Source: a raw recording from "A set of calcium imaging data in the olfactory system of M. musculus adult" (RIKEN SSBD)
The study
Two-photon GCaMP imaging of olfactory sensory neurons and of mitral/tufted cell dendrites in living adult mice under controlled nasal airflow. The collection varies airflow rate, odor, dilution, and periodic versus continuous airflow; each movie is one trial.

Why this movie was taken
It is one butyric acid trial (1:100, read from the label 'Bu100') in a tracheotomized mouse, with artificial sniffing at one cycle per 0.6 s (inferred). GCaMP3 reports calcium in mitral/tufted cells of the olfactory bulb (dendrites in glomeruli, inferred). Both panels show the same 334 x 24 µm strip, 0.66 µm per pixel. Top: gray fluorescence. Bottom: dF/F against the mean of 48-53 s; black no change, red +30%, yellow +80%, white +150% or more (clipped), blue -25%, cyan -50%. There are 282 frames, 0.099 s apart, each the mean of 3 scans, covering 48.0-75.8 s of an 81 s recording. Odor lasts 12 s; onset was not recorded and is inferred at about 55 s from other trials, so offset would be near 67 s. No motion or bleaching correction; detector offset not subtracted. The trial was not selected for its content and may be uneventful.

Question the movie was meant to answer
Does mitral/tufted calcium change around the odor period, where along the strip, in which direction, and with any relation to the sniff cycle?

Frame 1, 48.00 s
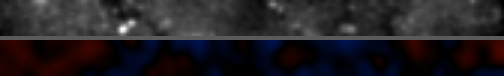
Mitral and tufted cells, the output neurons of the olfactory bulb, are at rest here before the inferred odor onset. Each typically sends a primary dendrite into one glomerulus, where its tuft receives glutamate from sensory axons that share one odorant receptor. Periglomerular and short-axon cells inhibit those axons and tufts, so odor can raise or lower output cell activity. Because GCaMP3 reports calcium entering with spikes and synaptic input, both directions may be visible, although decreases are harder to detect from a low resting level.

The tracheotomy separates breathing from nasal airflow, so the pump sets the sniff. Airflow alone can drive some sensory neurons in other preparations; the trial asks what butyric acid adds to that rhythm.

The resting dendrites form mottled neuropil patches, probably parts of several glomeruli, separated by darker gaps. The compact bright spots may be thick dendrites or tufted cell bodies. Calcium is near its pre-odor mean almost everywhere: the broad patch at the end nearest the brightest paired spots is slightly above it, and much of the middle is slightly below. These small differences could reflect sniff phase, spontaneous firing, noise or slight tissue movement, and one frame cannot separate them.

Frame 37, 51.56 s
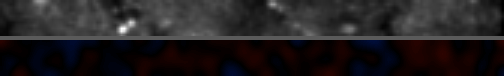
The mitral and tufted cells are already weakly paced by the sniff pump, well before the inferred odor onset. Calcium in the far-end patch, the broad patch farthest from the brightest paired spots, swings by only about 4% either way, but it crests roughly every 0.6 s (near 49.1, 49.7, 50.2, 50.9 and 51.6 s). The patch beside the paired spots and the middle share that period at 2-3%. In rodents under artificial sniffing, airflow alone excites sensory axons in about half of glomeruli (PMC13116878), so a small airflow-driven volley on each cycle is the likely cause, though traces of background odor could help. Movement fits poorly, because the high-contrast paired spots hardly pulse and the tissue barely shifts.

The cycles are unequal. The far-end patch makes its largest crest at 50.87 s, about +10%, and drains within about 0.4 s; the opposite patch makes its own at 49.0-49.1 s, about +8%. Such variation could come from fluctuating sensory firing and local inhibition.

The middle crests a little before the far-end patch, by less than one frame, so glomeruli probably receive or transmit the airflow volley at slightly different phases.

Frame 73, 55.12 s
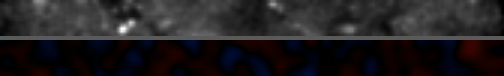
Before the inferred odor onset, the mitral and tufted dendrites keep following the pump weakly, and the far-end patch produces one outsized volley. At 52.75 s its calcium reaches about +13% across nearly the whole patch, then returns to its mean within 0.3 s. The patch keeps its outline, so a shared calcium transient is likelier than movement. The crest falls on the patch's 0.6 s rhythm, so an airflow-driven sensory volley, strengthened by dendritic coupling, is a better explanation than spontaneous firing alone.

The patch at the opposite end, before the brightest paired spots, also pulses: it crests at about +5 to +6% near 52.16, 52.75, 53.34 and 53.84 s and falls back to about its mean between. Both ends therefore share one common rhythm, while cycle-to-cycle strength differs, as expected if glomeruli receive separate sensory inputs.

The far-end patch is then quieter, dipping to about -7% near 54.2 s and cresting only weakly. By 55.12 s calcium is near baseline, with no odor response yet.

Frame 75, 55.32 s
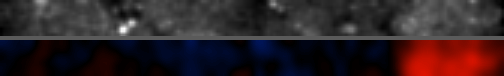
The mitral and tufted dendrites of the far-end patch fire together, in what may be the first butyric acid response. Their calcium sits at or slightly below its mean at 55.22 s, and one frame later GCaMP3 is up to roughly +30% across nearly the whole patch. The rise stops at the darker gap beside it, and the patch keeps its outline, so a glomerulus-wide calcium influx fits far better than tissue movement. Probably a volley of glutamate from sensory axons sharing one receptor triggered bursts that external tufted cells and dendritic coupling spread through the tufts within about 0.1 s.

The time matches the inferred odor onset, and this rise is stronger than the earlier ones. Still, this same patch produced brief bursts before odor, so a spontaneous or airflow-driven event is not excluded; persistence or repetition on later sniffs would favor odor. The other patches stay within flicker, and their faint dips are too small to indicate lateral inhibition.

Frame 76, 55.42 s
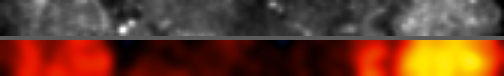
Butyric acid now probably drives several groups of mitral and tufted dendrites, in sequence. In the far-end patch, calcium climbs from about +30% to about +80% in one 0.1 s frame, well beyond its pre-odor bursts. The patch before the bright paired spots, near baseline a frame ago, reaches roughly +30%. A small curved structure beside the far-end patch's dark gap also rises slightly above +30%, perhaps a tufted cell body or a piece of another glomerulus.

The paired spots stay near baseline and the middle rises only faintly, so tissue movement or a uniform airflow effect explains this poorly. The onset delay between the end patches, about one frame, probably reflects sensory axons with different receptor sensitivities, although a weaker input could simply cross the noise later. This recruitment makes an odor response much likelier than another spontaneous burst; repetition on later sniffs remains the test. No patch shows clear inhibition.

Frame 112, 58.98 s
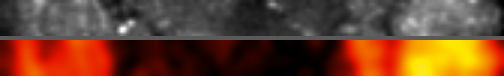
The mitral and tufted dendrites answer butyric acid with a strong first volley that settles into a train of volleys, one per inferred sniff. In the far-end patch the first two merge: the core is clipped at +150% for most of 55.7-56.4 s. Patch calcium then crests every 0.6 s, lower each time, from about +145% near 56.7 s to +110% by 58.5 s, and drains deeper between crests, to about +53% at 58.88 s. The area around the curved structure peaks near +117% at 56.21 s and the opposite patch near +98%; their crests fall to about +80% and +75%, their troughs to about +45% and +35%. The whole area around the curved structure responds, so it is more likely part of another glomerulus than one tufted cell body.

Each crest of the far-end patch leads the opposite patch by roughly 0.1 s, probably because its receptor is more sensitive or its pathway faster. This repetition makes an odor response the clear reading.

The middle also pulses, reaching about +25 to +29% near 56.2-56.4 s. Later crests are about +13 to +21% on the side nearest the paired spots, but under +10% toward the curved structure, where the early response is lost faster.

Sensory adaptation and periglomerular feedback onto axon terminals and tufts probably trim the first volleys, while each sniff renews the drive.

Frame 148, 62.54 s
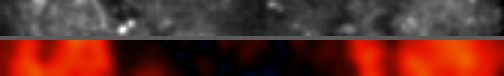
Butyric acid still drives the same dendrites once per sniff, but mitral and tufted output is declining glomerulus by glomerulus. In the far-end patch, crests fall from about +104% at 59.08 s to +76% at 62.15 s and troughs from about +51% to +36%. The area around the curved structure declines too, with crests falling from about +75% to +58%, while the opposite patch keeps cresting at about +71 to +79% and emptying to about +35%. Far-end and opposite crests are therefore close to equal by the end, although the far-end patch still peaks about 0.1 s earlier in each cycle.

Bleaching or a general loss of odor would not readily spare the opposite patch. More likely, the strongly driven sensory axons adapt more, or recruit more GABAergic feedback onto their terminals; calcium alone cannot separate these. In anesthetized mice, habituation after longer odor exposure was traced mainly to the sensory neurons themselves (PMC4585128).

The dark gap beside the far-end patch dims too, so its signal is probably partly out-of-focus light from responding neighbours. Inside the opposite patch, a weakly responding notch keeps its place throughout, suggesting less-driven dendrites or intruding non-responding neuropil.

The middle keeps a small pulse on each sniff, and shows no lasting decrease.

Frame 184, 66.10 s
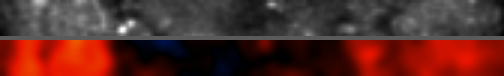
The far-end patch keeps losing its odor response sniff by sniff, so its mitral and tufted dendrites no longer peak above those of the opposite patch. Far-end crests slip from about +76% at 62.74 s to +64% at 65.71 s and troughs from about +37% to +23%. The opposite patch loses little, cresting at about +66 to +71% and emptying to about +31 to +34%. The two now peak about equally, and only between volleys does the opposite patch hold more calcium, because its slightly later volleys start from a higher floor. The area around the curved structure eases from about +52% to +42% at its crests.

Since the opposite patch nearly holds, butyric acid is probably still arriving, and the far-end loss precedes the inferred offset. The most strongly driven input fading most fits receptor adaptation or presynaptic GABAergic feedback, as suggested earlier. Within the far-end patch, the side facing the dark gap stays weaker than the deeper dendrites at both crests and troughs, so drive is probably uneven within one glomerulus, or the patch spans more than one.

A dip on the paired spots lasts only from 63.04 to 63.14 s, more like a small movement of a bright edge than inhibition.

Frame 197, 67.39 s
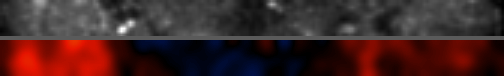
The mitral and tufted dendrites follow the inferred sniff rhythm, each volley of sensory input raising calcium that largely decays before the next. In the far-end patch, GCaMP3 rises from about +23% at 66.10 s to about +59% at 66.30 s, falls to about +21% by 66.70 s, then climbs to about +54% at 66.90 s. The opposite patch swings from about +32% to +66%, but is highest at 66.40-66.50 s, after the far-end patch has begun falling. This lag of about 0.1 s is the same on cycle after cycle through the odor period, and it repeats the order seen at odor onset, so different receptor sensitivities or axon latencies probably set it. Outlines stay put, arguing against movement.

At 67.39 s calcium is still draining, with the far-end patch near +10%, although the patch had begun its new rise by this point of the last two cycles. That may be the first sign of odor offset, but a late sniff would look alike. The middle's faint dip fits a trough better than lasting inhibition.

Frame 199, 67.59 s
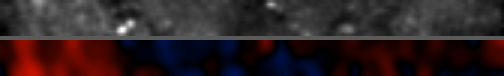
The mitral and tufted dendrites are probably losing their butyric acid drive, as calcium drains from all the responding glomeruli without a new volley. In the far-end patch, GCaMP3 falls from about +15% to patchy values near baseline, although its peaks around 66.30 and 67.00 s predict renewed calcium by now. A missed volley favors odor offset over the late sniff considered earlier, though one skipped or weak cycle remains possible.

The opposite patch drops from about +30% to +15%, below its previous trough of +35%, with most of its loss in the first 0.1 s. It still holds more calcium than the far-end patch, fitting its later peak. A band at its outer side stays near +25%, so some dendrites may be clearing calcium or losing input more slowly.

The middle stays faintly below its mean, but the dips keep changing shape, so weak inhibition cannot be separated from noise or slow signal drift.

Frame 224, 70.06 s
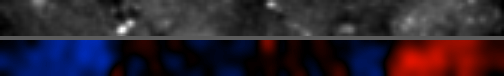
The odor-driven volleys have probably ended, and the end glomerular patches now diverge. The opposite patch empties its odor-evoked calcium, with the outer band lasting longest, then sinks below its pre-odor mean and stays near -13% from about 68.6 to 70.06 s. The area around the curved structure, the other later responder, falls to about -7%. This is the first sustained decrease in the trial, and the opposite patch also loses its pre-odor sniff rhythm. Its mitral and tufted dendrites probably receive less sensory drive, as in other mice where suppressed mitral and tufted calcium usually accompanied reduced glutamate input (PMC8059884); lingering GABAergic inhibition or afterhyperpolarization could add to it. A general focus change or bleaching fits poorly, since the middle falls only about 2-3% and the paired spots hardly change.

The far-end dendrites dip to about -8% at 67.98 s, then pulse once per sniff, at 68.28, 68.87, 69.47 and 70.06 s, growing from about +8% to +20% and returning near baseline between. These crests come about 0.13 s later in the pump cycle than the odor volleys did, at the phase of the patch's weak pre-odor rhythm. That favors returning airflow-driven input over lingering butyric acid, although a much weaker odor could also act late.

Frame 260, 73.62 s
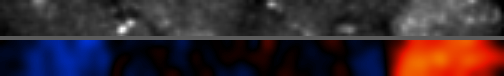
The airflow-phase volleys of the far-end patch grow abruptly after the inferred odor offset, while the other odor-responding groups stay suppressed. Its mitral and tufted dendrites still fill and empty once per sniff: crests step from about +20% at 70.06 s to +35% at 70.66 s, then reach about +33 to +41% on every cycle through 73.62 s, and calcium drains to about +2 to +11% between them. These crests are about three times the largest pre-odor volley, but keep the pre-odor phase. Lingering butyric acid should fade rather than grow and hold, so a stronger response to airflow is likelier, perhaps through recovery from adaptation, rebound as GABAergic inhibition lifts, or a change in centrifugal drive; none is measured here.

The opposite patch remains flat at about -13%, and the area around the curved structure at about -8%, right beside the pulsing patch. Both responded later than the far-end patch at odor onset, and both are now reduced and almost without sniff rhythm, consistent with lost sensory drive or prolonged inhibition. Their steady levels make progressive drift or bleaching unlikely. The narrow dark gap between the curved area and the far-end patch shows a mixture of its two neighbours.

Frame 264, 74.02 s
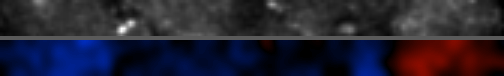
The mitral and tufted dendrites of the far-end patch end one more sniff-timed volley, and their calcium drains together within about 0.4 s. Averaged over the patch, GCaMP3 slips from about +41% to +37% by 73.72 s, then falls to roughly +26%, +17% and +12% in the next three frames. The slower first step suggests that influx tapers before clearance and sensor decay dominate. The end of a brief sensory volley, perhaps shortened by periglomerular inhibition, is the probable cause, since the patch has emptied in the same way after each recent crest.

The patch's outer edge holds the least calcium at crest and trough alike, perhaps reflecting weaker drive to those tufts or a glomerular margin. The opposite patch stays near -13% and the area around the curved structure near -8% as their active neighbour fades, so neither decrease tracks far-end activity within a sniff. Slow inhibition or a lasting loss of sensory drive fits better.

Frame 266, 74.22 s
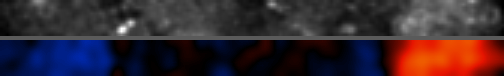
The mitral and tufted dendrites of the far-end patch fire another shared volley, refilling with calcium just after emptying. Patch GCaMP3 climbs from about +12% to +23% and then +38% in 0.2 s, close to its level at 73.62 s and one inferred sniff later. External tufted cells can burst rhythmically by themselves in other preparations, but an intrinsic rhythm would have to hold the pump's period through the whole series of crests since odor offset, so sniff-timed input is much likelier.

Most of the patch rises together, the side facing the dark gap only slightly higher at 74.12 s, consistent with shared sensory input and dendritic coupling. The crest keeps the late phase of the pre-odor rhythm, which again favors airflow acting on a recovered or sensitized input over residual butyric acid.

The opposite patch stays about 13% below its mean and skips this cycle, so its dendrites are probably still suppressed or without effective sensory drive. The middle rises by a few percent along with the far-end patch, from just below its mean back to it.

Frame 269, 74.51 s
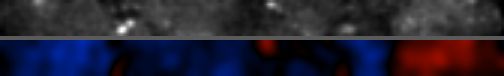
The mitral and tufted dendrites of the far-end patch end this volley as they ended the last: influx probably stops and calcium drains across the whole patch. GCaMP3 slips from about +38% to +34% by 74.32 s, then falls to roughly +22% and +12%, close to the decay after 73.72 s. Two matching falls 0.6 s apart again fit a volley set by the pump. Adequate emptying between volleys probably needs both a brief sensory input and feedback inhibition.

The outer edge again holds the least calcium, having also risen least, so its dendrites may be consistently less driven, or lie at the glomerular margin.

A compact bright structure in the middle rises to only about +16% for one frame as the patch falls; noise or slight movement of a bright edge explains that better than a firing cell. The opposite patch stays about 13% below its mean through another full cycle. The middle dips to about -5% at this phase, as part of the same weak sniff rhythm it showed before odor.

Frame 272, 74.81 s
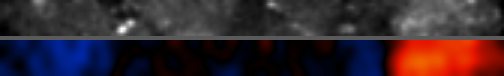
The mitral and tufted dendrites of the far-end patch run through another cycle on schedule, which keeps sniff-timed volleys the best reading of the late activity. Calcium drains to about +9% at 74.61 s, then GCaMP3 climbs to roughly +21% and +37% in the next two frames. This low point comes about 0.6 s after the one at 74.02 s, and the high levels at 73.62, 74.22 and 74.81 s are similarly spaced. An intrinsic rhythm would have to match the inferred pump period by chance, or be entrained by it.

On this cycle the side facing the dark gap leads slightly, at about +25% against +17% deeper in at 74.71 s, before the rest catches up. These tufts may receive somewhat stronger or earlier sensory input, though a difference well under one frame is near the limit of the sampling. Similar high levels suggest little adaptation from cycle to cycle.

The opposite patch stays about 13% below its mean, without a matching volley. The compact middle structure flickers independently of this rhythm, which supports noise or slight movement.

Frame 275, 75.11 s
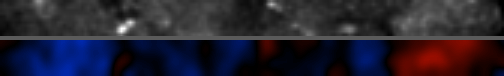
The mitral and tufted dendrites of the far-end patch finish another volley, and their calcium drains on nearly the same schedule as before. GCaMP3 eases from about +37% to +31% at 74.91 s, then falls to roughly +21% and +12%, closely matching the falls after 73.62 and 74.22 s. The slower first step again suggests that influx tapers before clearance dominates. Because the fall is probably near the sensor's own decay speed, the calcium signal left between volleys may be carryover rather than continued firing.

The outer edge again holds least, near baseline at one corner, while a core deeper in keeps more. That repeated pattern favors a stable difference in drive or a glomerular margin over chance.

The opposite patch stays about 13% below its mean. The middle nearer the paired spots sinks to about -4%, as it does near each far-end trough. A decrease that returns at one sniff phase is weak airflow-locked input falling away, rather than drift or lateral inhibition.

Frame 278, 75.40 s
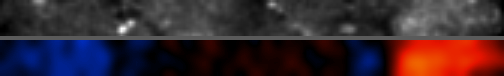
The mitral and tufted dendrites of the far-end patch fire another volley on schedule, so the strong late rhythm now holds over nine crests, one per 0.6 s since 70.66 s. Calcium drains to about +8% at 75.21 s, 0.6 s after the previous low, then GCaMP3 climbs to roughly +18% and +36%. This regularity strongly supports pump-timed sensory volleys. They keep the phase of the weak pre-odor rhythm, later in the cycle than the odor volleys, so airflow is the likelier drive than residual butyric acid. The crests are not weakening, so adaptation or accumulating inhibition has little visible effect here. The side facing the dark gap again becomes strongest, with most of the patch joining.

The middle turns from faintly reduced to faintly raised as this volley rises, as it has on earlier cycles, so weak sniff-related input is likely. Scattered light from the far-end patch is a poor explanation, because the area around the curved structure, which lies between them, hardly pulses.

The opposite patch stays flat about 13% below its mean, without a volley: its suppression or loss of drive is local, and its steady level argues against drift.

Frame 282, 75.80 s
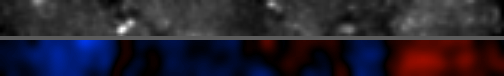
The mitral and tufted dendrites of the far-end patch complete one more volley, and calcium drains from the whole patch as the recording ends. GCaMP3 holds near +36% at 75.50 s, then falls to roughly +27%, +16% and +12%. This low level comes about 0.6 s after the one at 75.21 s, again as sniff-timed volleys predict. Influx probably stops within about 0.1 s, so the rest of the fall is mostly clearance and sensor decay. The core nearer the dark gap and a small spot farther out keep the most calcium, fitting uneven drive among the tufts.

The middle nearer the paired spots turns faintly reduced again, about one cycle after its dip at 75.11 s, in keeping with its weak sniff rhythm.

The opposite patch stays about 12-13% below its mean, without a volley. Whether inhibition or adapted input holds it there remains unresolved; slow drift is unlikely, because the level has been flat for about 7 s. Airflow remains a likelier drive for its active counterpart than residual butyric acid, but only an odor-free trial could settle it.

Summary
Mitral and tufted dendrites pool input from sensory axons sharing one receptor, while local GABAergic cells restrain axons and tufts; GCaMP3 reports the resulting calcium. Before odor, calcium already pulsed weakly with the 0.6 s sniff (about 4% in the far-end patch, 2-3% in the opposite patch and middle), with the largest volley, about +13%, in the far-end patch at 52.75 s. From 55.32 s that patch led a response: the opposite patch and the area around the curved structure joined by 55.42 s, and the far-end core was clipped at +150% for most of 55.7-56.4 s. One volley per sniff followed until about 67 s. Far-end crests fell from about +145% to +54%, while the opposite patch, after its first two volleys, declined only from about +80% to +64%; the middle pulsed weakly. The volley due at 67.5 s was missing, fitting odor offset. The opposite patch then stayed flat about 13% below its mean and the curved-structure area about 8% below. The far-end patch resumed pulsing at 68.28 s, stepping to about +35% per sniff from 70.66 s. Adaptation, feedback inhibition and changed airflow drive probably shaped these differences, but none was measured.

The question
Largely answered. Calcium clearly rises around the inferred odor period in both end patches and around the curved structure, and weakly in the middle (up to about +25-29%, briefly). Afterward it falls below baseline in the opposite patch and around the curved structure from about 68.2-68.6 s to the end; the level is steady and local, so progressive drift or bleaching is unlikely, though a small local focus change is not excluded. Sniff relation is strong: a 0.6 s rhythm runs before, through and after odor in the far-end patch, and through odor in every responding region, while the opposite patch almost loses it afterward. During odor the far-end crests come about 0.13 s earlier in the cycle than before or after. Pump phase and odor timing were not recorded, and a single trial without an airflow-only comparison cannot prove the cause.

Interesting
1. After odor, the far-end patch pulses more strongly than before odor while the opposite patch and the curved-structure area stay suppressed and nearly lose their rhythm. The late volleys grow, hold and keep the pre-odor phase, favoring altered airflow drive over residual odor. In other mice, mitral and tufted suppression usually accompanied reduced glutamate input (PMC8059884). The divergence is clear, its cause unknown. Test with clean-air and airflow-off trials, glutamate imaging and local GABA receptor blockers.

2. Odor shifts timing as well as strength: the far-end patch moves about 0.13 s earlier and leads the opposite patch by about 0.1 s on every sniff, whereas before odor it crested slightly after it. Receptor sensitivity or sensory axon latency could order glomeruli within a sniff. Confidence is fairly high that the lag is real, since it repeats throughout the odor period, but lower for its cause. Test with recorded pump phase, faster imaging and several dilutions; stronger odor should shorten the lag if sensitivity sets it.

3. Within the far-end patch, the outer edge is weakest at every phase, and in the late volleys the side facing the dark gap leads by only about 0.01 s, a lead absent during odor. Tufts may receive uneven airflow drive, or the patch may span two glomeruli. Confidence is low. Test with a volume stack, labeled single mitral cells and averaging over many cycles.

